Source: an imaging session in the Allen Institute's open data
# The first run after a rest widens the response of visual cortex

This mouse kept stopping and starting. In one hour in front of a screen she set off 107 times, sometimes after a pause of one second and sometimes after more than two minutes. Running is known to strengthen responses in mouse visual cortex (Niell and Stryker, 2010), and is often pictured as a volume control that stays up while the legs move. Her upper cortical layers behaved differently. A run after a long rest briefly almost tripled their activity, and the effect wore off the more she ran.

Running had three distinguishable effects here. It gave a modest, lasting lift to the cells best suited to the scene. It briefly amplified cells that the scene drove only weakly. And when the screen was blank it drove about ten cells hard, which fell silent as soon as pictures appeared.

## The circuit and the experiment

Excitatory cells in layer 2/3 of primary visual cortex combine visual input from layer 4 with input from their neighbours, feedback from other areas and chemical signals of arousal. They send the result to higher visual areas. Local inhibition keeps most of them silent most of the time.

The mouse was a three-month-old female from the Allen Institute's V1 Deep Dive project, with the calcium indicator GCaMP6s in her excitatory neurons. Her head was fixed under a two-photon microscope. Six planes, nominally 146 to 226 µm deep, were imaged about six times a second. Many neurons appeared in more than one plane, so the 1,665 detected outlines amount to about 982 cells. She had no task. She saw drifting gratings that either filled the screen or formed a 30° patch, sparse light and dark squares, natural pictures, a two-minute film and five minutes of plain grey. She ran for 40% of the time, at a median of 24 cm/s.

The cells were selective and sparing. Of the 982, 52% followed the film reliably, 34% were tuned to full-screen gratings, 28% to the patch and 21% to particular pictures. Sparse squares revealed a receptive field in 10%. Chance would give about 1% in each case. While she was still, only 2 to 3% of cells gave a clear calcium transient in any second of stimulation.

Below, "activity" means the summed size of those transients, an indirect measure that favours bursts of spikes. Counting the faintest events too shrinks a nearly threefold rise to about twofold. Running is compared with stillness under the same kind of stimulus. Ranges in brackets are 95% intervals within this session.

## 1. The effect of running wears off and is restored by rest

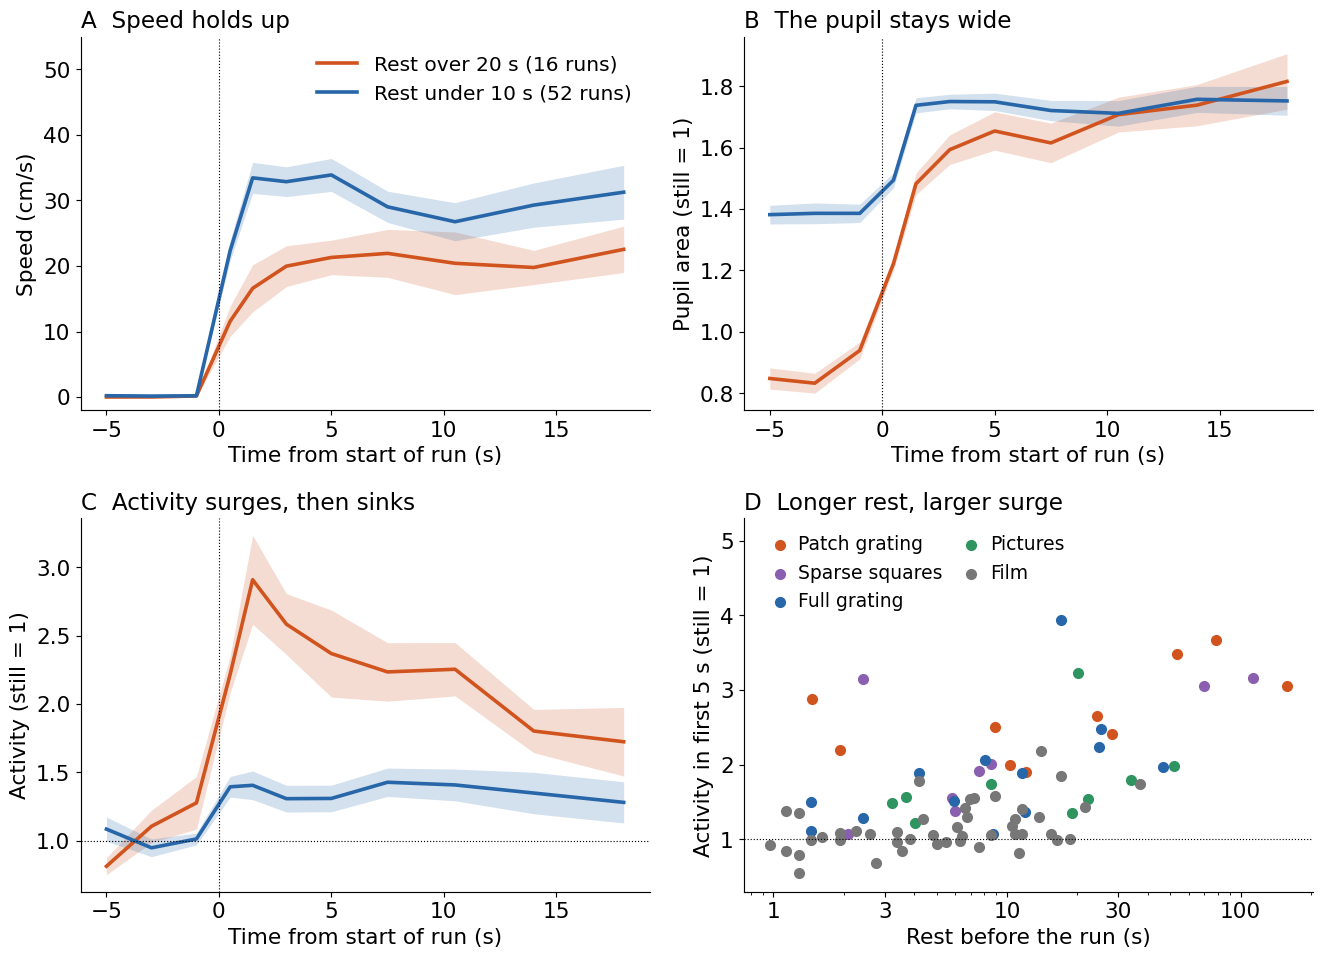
In the 16 runs that followed more than 20 s of rest during visual stimulation, activity reached 2.9 times its still level within two seconds (panel C; shading shows standard errors). It then sank, to about 1.7 times in the five runs that could be followed beyond 16 s. Speed held up and the pupil went on widening (A, B). The fall occurred within individual runs, in eight of the nine that were long enough to compare. Runs after pauses shorter than 10 s were faster, yet lifted activity only about 1.4 times.

The surge grew with the length of the rest (D). In the first five seconds of a run, median activity was 1.1 times the still level after pauses under 5 s, and 3.1 times after rests over 40 s. Much of that contrast arises because most short pauses fell in the film, where running did least. Outside the film, activity rose 2.6 times after rests over 20 s and 1.9 times after pauses under 10 s. Allowing for the stimulus, longer rests still gave larger surges (correlation 0.51 across 86 runs), although pictures showed no clear trend.

The circuit behaved as though it remembered the last 40 to 80 s. When the mouse had been running for 80% of that recent past, her running activity was 40% lower (31 to 47%) than when she had been running for 20% of it. The decline appeared under all five kinds of stimulus and in both halves of the hour. Speed mattered little. In held-out stretches it predicted under 5% of the population's fluctuation, whereas simply knowing whether she ran predicted 13%. Letting that effect differ between scenes gave 21%, and adding recent running gave 28%.

The decline was essentially unchanged away from eye movements, away from a dark band that was probably the shadow of a blood vessel, and after stronger removal of the glow from surrounding fibres. Arousal, however, cannot be separated from running. A small pupil before a run predicted the surge as well as a long rest did. The cells may therefore be responding to the step from a quiet state to an alert one.

Other work offers a mechanism. Noradrenaline axons in cortex become active around the start of walking and then decay, while acetylcholine axons stay active throughout (Reimer et al., 2016). A fading signal on top of a steady one would produce this time course. So would a steady signal acting on cells and synapses that adapt. Neither transmitter was measured here.

## 2. Weakly driven cells gain most from a fresh run

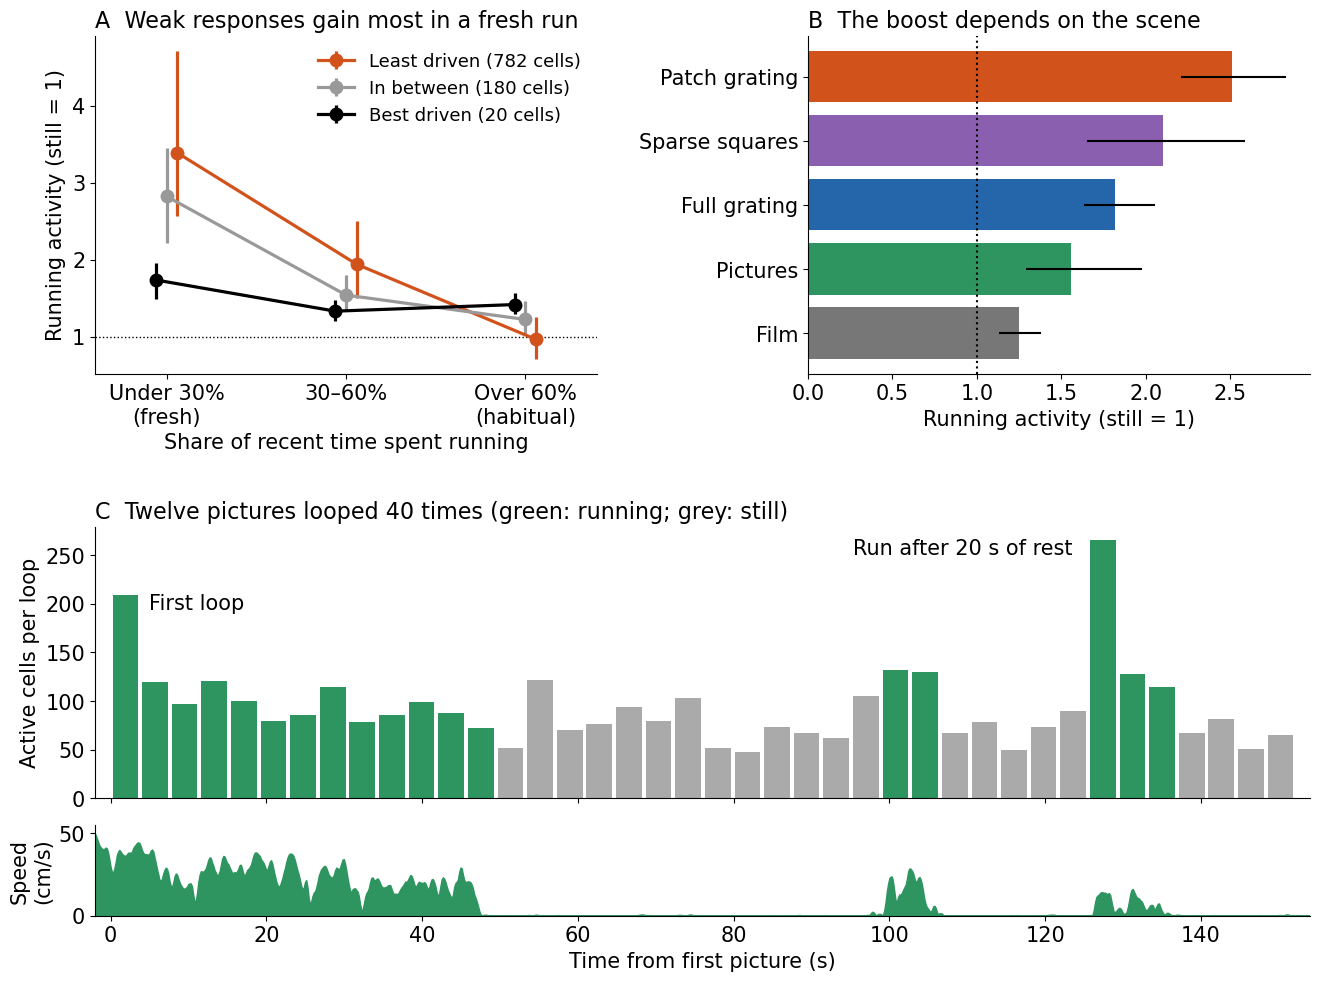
Each grating, run of pictures or second of film had its own small set of best-driven cells, identified from its other showings. The best 20, just 2% of the population, supplied 46% of all activity in the still mouse. Running treated them gently. Their activity rose 1.7 times when running was fresh and remained 1.4 times higher when it had become habitual (panel A).

The 782 cells least driven by the same stimulus rose 3.4 times when running was fresh, and not at all when it was habitual. The habitual state came mostly from the film, and under gratings these cells stayed elevated. Even allowing for the scene, a shift from 20% to 80% recent running cut the poorly driven cells by two thirds. It left the best-driven cells almost unchanged.

The surge itself was shared. The least-driven cells supplied 37% of the extra activity, the best 20 supplied 26% and the 180 in between the rest. Nor did it come mainly from cells that were always quiet. The quarter of cells most active across all stimuli supplied over half of it, and the quietest half about a fifth.

Fresh running did widen the set of cells visibly taking part. A median of 112 cells were active in the first four seconds of a run after a long rest, against 48 in an equal period shortly before. The extra activity did not obscure the stimulus. Setting aside the rise shared by all cells, 300 cells identified the direction of a full-screen grating on 80% of still trials and 84% of fresh running trials. For the patch the figures were 61% and 83%, although there were only 23 fresh trials, and a simpler readout of all cells gained nothing from running.

The likely mechanism is a threshold. Many cells probably receive visual input that leaves them just short of firing. A small shared push would multiply their output while adding proportionally little to cells that already fire. But the size of this contrast depends on the measure. An equal boost to every cell would produce a third or more of it just by making small transients detectable.

## 3. A new scene recruits a crowd too, and a run can bring one back

Twelve pictures were shown in a 3.8 s loop, 40 times over (panel C above). The mouse happened to be running already when they began, and kept going for twelve loops. The first loop activated 209 cells, the second 120, and loops five to twelve an average of 91. Again the change fell mainly on the margins. Poorly driven cells were five times as active in the first loop as in those later ones, and the best-driven cells 1.8 times. The pictures followed five minutes of grey, so ordinary adaptation to contrast could explain the fall.

Once she stopped, a typical loop activated about 70 cells. Then, on the 34th loop, she broke into a slow trot after 20 s of rest, and 266 cells became active. Pictures seen 33 times drew a larger crowd than at their first showing, when she had been running more than four times as fast.

The two crowds overlapped only in part. Of 109 normally quiet cells that answered the first loop, 32% returned, compared with 14% of other quiet cells. The overall patterns of extra activity were barely related (correlation below 0.1). This was also a single episode, and an earlier run in the same block, after a longer rest, reached only 132 cells.

A reasonable guess is that the layer pares its response down to a core of cells whenever conditions hold steady, and that a change in either the scene or the animal loosens it again. The pupil also widened when the pictures began, so a pulse of arousal could lie behind both events.

## 4. Running adds most to a small grating and least to the film

Running multiplied activity by 2.5 under the patch, 2.1 under sparse squares, 1.8 under full-screen gratings and 1.6 under pictures (panel B above). Under the film the factor was only 1.25 (1.13 to 1.38). The mouse ran most during the film, 63% of the time against 31% elsewhere, so the effect had partly worn off. But at equal recent running the order stayed the same, from 2.2 for the patch down to 1.4 for the film.

The film's small net change hid movement in both directions. Running reliably raised the activity of 9% of cells and lowered that of 3%. Under the patch it raised 18% and lowered 1%. Chance would give about 0.5% each way.

The two grating sizes evoked nearly equal total activity in the still mouse. In the running mouse the patch evoked 1.4 times as much as the whole screen. Inhibitory wiring could explain this. During running, somatostatin interneurons, which inhibit excitatory cells, respond more to large stimuli. VIP interneurons, which restrain the somatostatin cells, respond more to small ones (Dipoppa et al., 2018). Other recordings, however, found the opposite, with running favouring large stimuli (Ayaz et al., 2013).

There may also be a ceiling. In the still mouse the film already evoked nearly twice the activity of gratings, and her pupil stayed wider during its pauses. Running brought all five kinds of stimulus within about a 1.5-fold range of one another. Inhibition that grows with total activity would act this way, but that explanation is untested.

## 5. On a blank screen, about ten cells carry the running signal

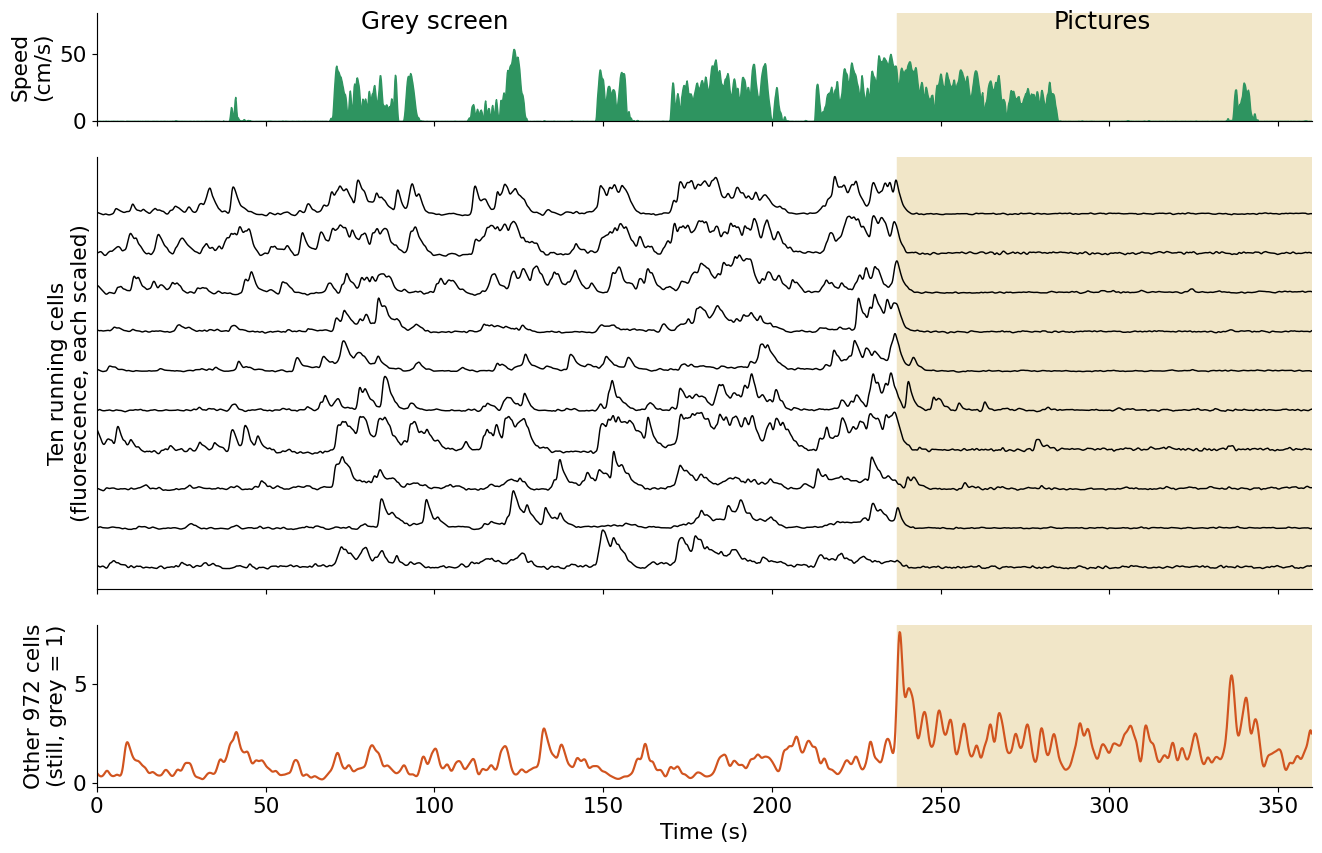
With only grey to look at, running still raised total activity 1.7 times. That average describes hardly any cell. Ten cells, picked from one half of the grey period and measured in the other, rose about sixfold and supplied 44 to 52% of all activity during running. The remaining 972 together showed no consistent rise, because weaker increases and decreases cancelled.

These few cells did not fade as a run continued. They were about four times above their still level in its first three seconds and 7.5 times above it after ten seconds.

What stopped them was a scene. When the pictures began in the middle of a run, all ten dropped, and their combined activity fell by 98% although speed went only from 28 to 23 cm/s. The rest of the population leapt up at the same moment. Shaking of the brain cannot readily explain a signal that vanishes while the running continues. Emptier screens suppressed them less. During running they kept half their grey-screen activity under sparse squares, a third under the patch and 10 to 14% under full-screen gratings or the film. Nor were these cells blind, since eight of the ten followed the film reliably.

They probably receive strong excitation linked to movement or arousal, together with inhibition driven by visual contrast. A target area listening to them could learn that the animal is moving and that there is little to see. The evidence comes from seven runs in one grey period. These cells had unusually clear signals, and their share falls to about a fifth if the faintest events are counted. The three runs that followed long rests also briefly raised the number of active cells from about 20 to 46, so a small surge may occur without a scene.

## 6. Grating size changes the responding cells but preserves the message

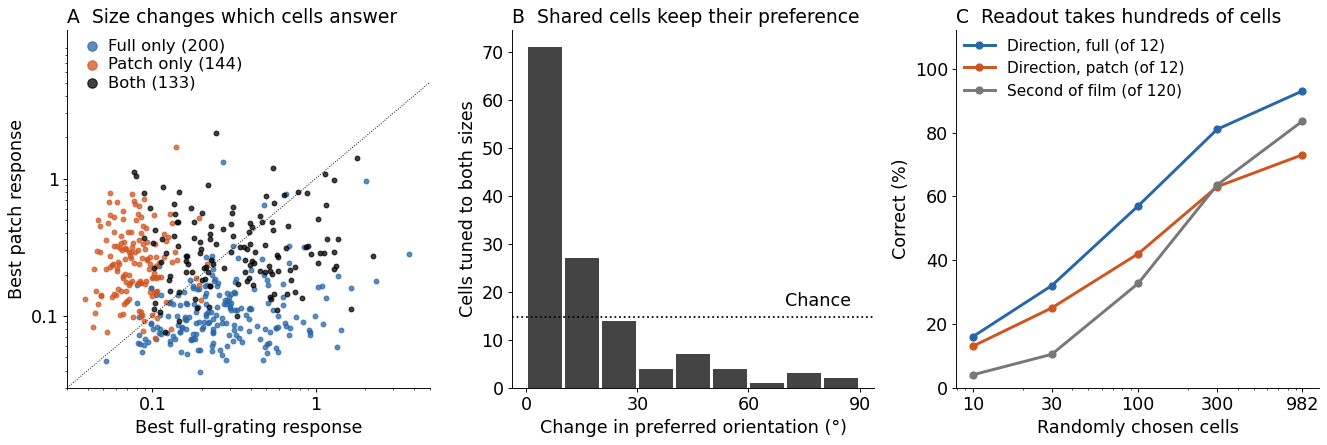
Of 477 cells tuned to gratings, 200 were detectably tuned only to the full screen, 144 only to the patch and 133 to both (panel A). Some of this turnover is noise, since two blocks at one size shared only 28 to 51% of their tuned cells, but blocks at different sizes shared just 17%. The typical patch-tuned cell kept 18% of its response when its preferred grating filled the screen. The typical full-screen cell kept 25% when its grating shrank to the patch. The population's patterns for the same grating at two sizes correlated at only about 0.2, against 0.5 to 0.75 for repeats at one size. The separation was just as clear in the still mouse.

The loss with enlargement is surround suppression, to which somatostatin interneurons are known to contribute (Adesnik et al., 2012). The loss with shrinkage partly reflects where the patch fell. Receptive fields shifted across the imaged tissue, and 37% of cells were patch-tuned on one side against 19% on the other. Full-screen tuning was about equally common on both sides.

Despite this turnover, direction could be read across sizes. The 133 shared cells changed their preferred orientation by a median of only 9° (B). Patterns learned from full-screen gratings identified the patch's direction, one of twelve, on 70% of trials, and the reverse worked on 79%. The shared cells alone did about as well. Without them accuracy fell to 41 to 45%. About one cell in seven thus carries most of the direction signal that survives a change of size, while the others may add information about extent and position.

## 7. The visual code is quick, thinly spread and steady over the hour

Tuned cells reached half their response about 0.15 s after a grating appeared, which is at the limit of this recording's resolution. Their combined response was 15 to 25% weaker in the grating's second second for the full screen, and 20 to 30% weaker for the patch, depending on how slowly the indicator fades. Yet three or four cells in ten grew stronger. Cells kept a loose order from early to late responders, with a rank correlation of about 0.4 between separate sets of trials. Differences in adaptation could produce this order, as could the time at which a moving stripe reaches each receptive field.

Because so few cells answer at once, reading the stimulus takes many (panel C). Thirty random cells identified full-screen direction on 32% of trials, 100 on 57% and all 982 on 93%, where chance is 8%. The whole population identified the exact second of the film, out of 120, 84% of the time. A hundred random cells managed 33%, but the hundred most reliable managed 78%. The surrounding fibres managed only about a third, so most of the detail belongs to the cells. Running could be told from stillness with 70% accuracy from 100 cells and 86% from all of them, against a chance level of 50%.

Little changed over the hour. Responses to single showings of the film were as alike 22 to 34 minutes apart (correlation 0.24) as two minutes apart (0.25). Activity in the second film block was 1.01 times that in the first, allowing for running. Full-screen direction patterns from the opening minutes still gave 88% accuracy three quarters of an hour later. Film responses are known to drift over weeks (Marks and Goard, 2021), but no such drift was detectable here. Stable wiring probably fixes what each cell prefers, while the animal's state decides how many cells get to express it.

## What this session adds

In this mouse, the effect of running could not be captured by one number. It ranged from almost nothing to about threefold, depending on the scene and on how she had spent the previous minute. A steady core of cells described the stimulus throughout, and more weakly driven cells joined in for seconds after a change. One possible use is to sample the world broadly just as the animal begins to move, then return to a cheaper, sparser code. That purpose is a guess. These results come from one animal and one small volume of cortex, with running that she chose herself and with no inhibitory cells identified.

